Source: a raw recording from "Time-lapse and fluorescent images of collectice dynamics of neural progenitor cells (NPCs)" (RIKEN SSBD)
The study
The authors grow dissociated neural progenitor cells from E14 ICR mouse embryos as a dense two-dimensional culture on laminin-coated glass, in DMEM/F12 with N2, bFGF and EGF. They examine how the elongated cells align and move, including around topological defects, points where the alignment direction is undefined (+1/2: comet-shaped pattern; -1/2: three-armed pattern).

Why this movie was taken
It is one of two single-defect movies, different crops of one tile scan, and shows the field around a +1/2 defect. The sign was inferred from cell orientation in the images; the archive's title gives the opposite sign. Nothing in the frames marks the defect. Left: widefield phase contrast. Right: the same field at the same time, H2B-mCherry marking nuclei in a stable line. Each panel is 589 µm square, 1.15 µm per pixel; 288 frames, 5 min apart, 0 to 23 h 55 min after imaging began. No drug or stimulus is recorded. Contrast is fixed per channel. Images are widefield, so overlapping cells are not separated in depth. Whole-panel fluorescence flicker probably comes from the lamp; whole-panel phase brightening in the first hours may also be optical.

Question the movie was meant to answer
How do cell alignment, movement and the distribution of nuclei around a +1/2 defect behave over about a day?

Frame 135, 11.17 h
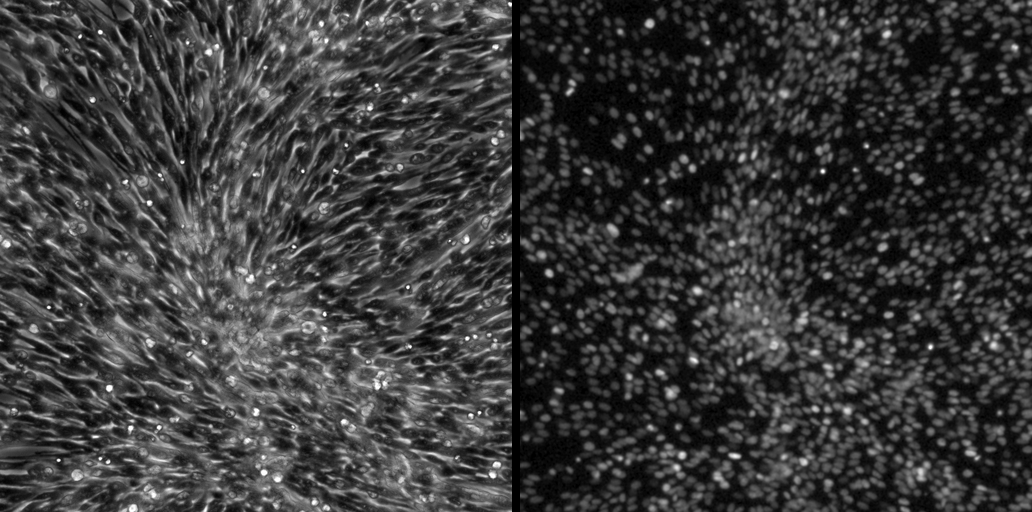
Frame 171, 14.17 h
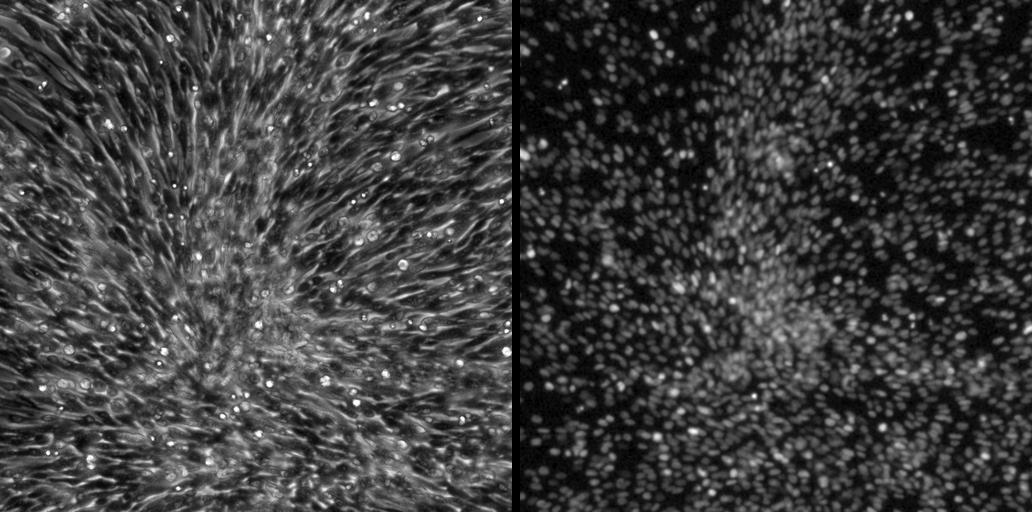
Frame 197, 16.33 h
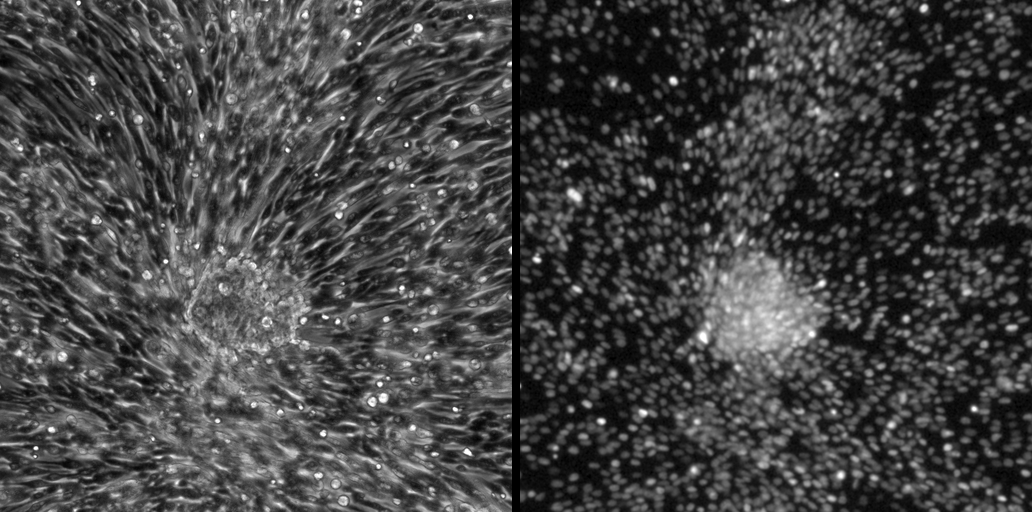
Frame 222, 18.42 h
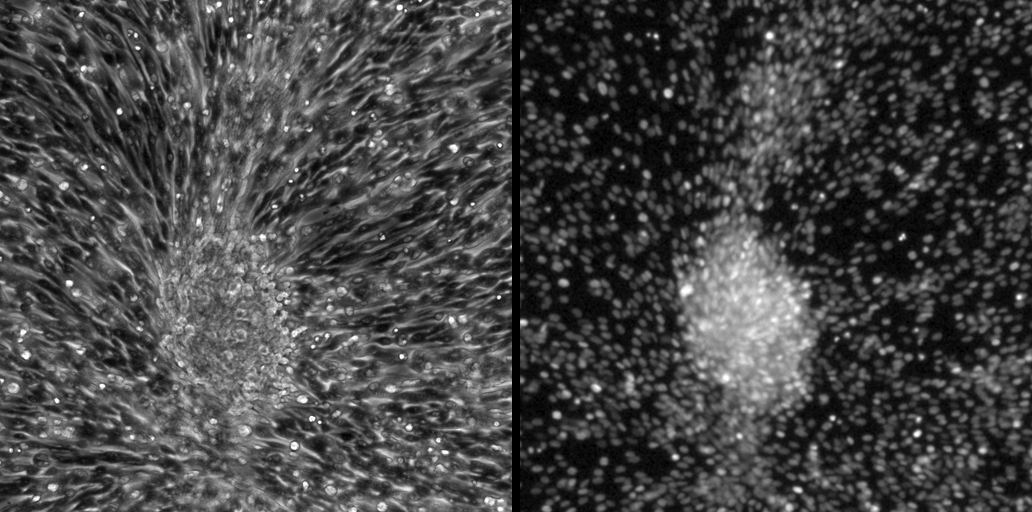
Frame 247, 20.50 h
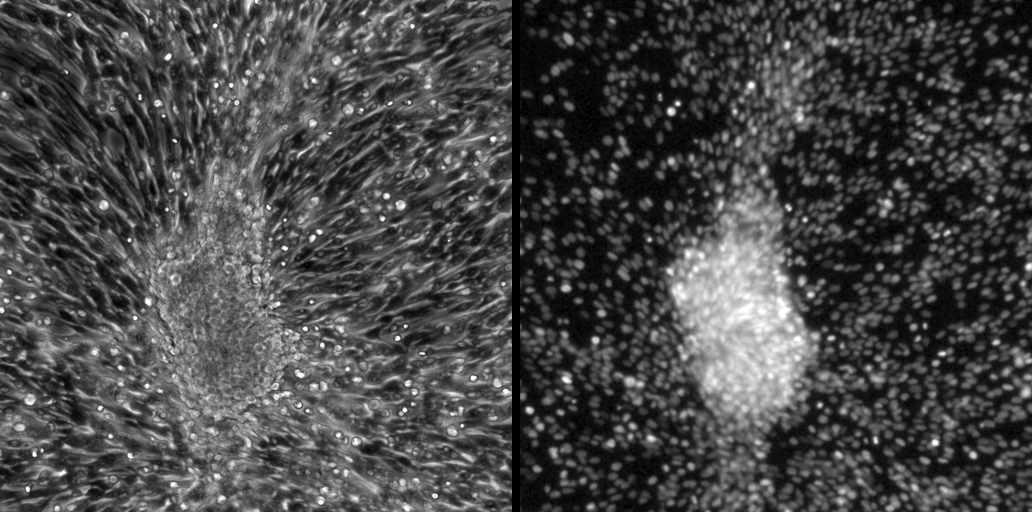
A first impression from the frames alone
Abrupt switch from a reversible crowd to a sharp-edged, multilayered mound. Seen: from about 7 to 14 h the nuclei at the core are only a diffuse crowd that tightens and loosens. Between 14.33 and 16.33 h they become a compact body with a sharp edge, and it never loosens again. Inference: steady inflow alone would predict gradual growth, so the system may cross a threshold, for example of density or of cohesion against laminin adhesion, as in dewetting of an active sheet. Division is too slow to explain a two-hour change.

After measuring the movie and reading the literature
Loose cell crowd compacts into a lasting mound
At the one comet-shaped alignment fault filmed in a sheet of mouse neural progenitor cells, a loose crowd that had thickened and thinned for hours began at about 14 hours to draw in cells from its immediate surroundings and became a lasting, sharp-edged mound, with strong inflow from further away following about two hours later.

This rests on one event at one +1/2 defect (1 of 1). Repetition, depth imaging and any test of cohesion, adhesion or contractility could not be run, and a sharp threshold in peak density came out against: the innermost core was denser at 12 h than at 14 h, then loosened.

Neural progenitors in dense culture stream along their long axes and crowd at a comet-shaped alignment defect. The first reader saw this crowd turn suddenly into a sharp-edged mound at 14.3-16.3 h. That holds up. Nuclear signal within 58 um of the core climbs slowly until 14.25-14.5 h, then six to eight times faster, the largest slope change of the movie. Earlier the crowd could lose 12-15% of its signal (5.6% in the last three hours before the kink); afterwards it never lost more than 1.4%. Edge contrast rose from about 2 to 3 by 16 h and 3.5 by 18 h, and phase shows a disc rimmed with rounded cells. "Abrupt" applies to the rate: the core fills until about 20 h.

Where the cells come from is informative. From 14 to 16 h the inner 86 um gained 34-48% for every centre tried, while the annulus out to 195 um lost 10-20%; none of 12 earlier windows shows a falling annulus. Without flicker correction the annulus merely stays level. Inward motion leaves its earlier range at 14.3 h (46-75 um), 15.1 h (75-109 um), 16.3 h (109-150 um) and 16.6 h (150-195 um); the innermost ring, where tracking is poorest, shows no change. Imposed motion appeared in the correct rings at about half size. Division would need a four-hour doubling time.

So a self-reinforcing local compaction that later recruits from afar is the best reading (about 60%). That the mound pulls, and that cells are layered, is inferred: widefield images project depth. Chance convergence followed by trapping (about 25%) remains open, and the wider 90 px integral fits an exponential equally well. Averaging over rings, lamp brightening and cropping could alter the size of the annulus loss, but not produce the mound, which both channels show. Dewetting is only a metaphor: no bare substrate opens.

The -1/2 field forms no comparable mound; a dense patch at its corner rises and fades, possibly leaving the view.

Mounds of these cells at +1/2 defects are known from the source study, unreadable here but so described by later papers. The nearest paper opened, on myoblasts, reports crowding before bilayering. What remains possibly new is the order: local compaction, then inflow spreading outward. The deciding test is to align many +1/2 defects by their own kink and ask whether distant inflow follows, with and without myosin II or N-cadherin.

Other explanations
1. Chance convergence: fluctuating inflow happened to be strong near the core at 14-16 h, and the cells then stayed. FOR: only one event; tail inflow is highly variable; Myxococcus layers start from such fluctuations. AGAINST: no relapse for nearly 10 h; edge and rounding; outward order of inflow. About 25% as the whole account; quite possible as the trigger.
2. Smooth exponential growth from defect-driven inflow, no threshold. FOR: 90 px integral over 5-17 h. AGAINST: inner-core kink, stall at 11.5-13.5 h, annulus not gaining. About 10%.
3. Local division. AGAINST: a 39-44% gain in 2 h needs a doubling time of about 4 h (established knowledge: NPC cycles are longer), and inward motion is measured. Under 3%.
4. Lamp, focus, contrast or averaging artefact. Far-field brightness rises about 10% at 14.3-15.5 h in both movies and affects the size of annulus depletion, but the kink survives both normalisers, all centres give the same sign of contrast, and phase shows the mound. Under 2% for the mound. A culture-wide trigger at about 14 h is not excluded.
5. Strict active dewetting: not testable; no bare substrate opens round the mound.

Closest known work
Nearest paper opened: PMC10019763. C2C12 cells accumulate at stationary +1/2 defects, peaking just before 3D structures form. Same: slow crowding, then a 3D transition. Differs: contractile, head-side, ordered crisscross bilayer that survives EGTA; it contrasts this with disorganised NPC clusters. Left as new against it: the order of events in NPCs (inner compaction while the annulus does not gain, inward motion spreading outward) and the size and time of the rate change, in one event.
PMC11754464 (opened): Myxococcus layer nucleation is rare, sudden and stochastic on a steady mean flow. Same: sudden event. Differs: bacteria, one added layer.
PMC8786814 (opened): theory of the wetting/dewetting transition; free-edged cluster, no defect.
PMC12247727 (opened): glioma defects influence cell density; no mound switch in the passages read.
Kawaguchi et al. 2017 (no PMC id, not opened; known through): same cells and movie, mounds at +1/2 defects. It may already report this order.

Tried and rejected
Logistic radial profiles: unstable before 14 h because there was no edge to fit; replaced by contour-following contrast. Edge gradient mixes amplitude with sharpness. First PIV: its -18 um/h near the core at 15 h did not repeat with denser sampling (-4.6 +/- 2.3 in the innermost ring) and is not relied on. The standard errors in a check for 14.25-16 h rest on three blocks and are too small; replaced by comparison with earlier windows. Counting nuclei fails inside the mound. Template matching found no overlap of the two crops. The validation at the end of a check crashed and was redone in a check.

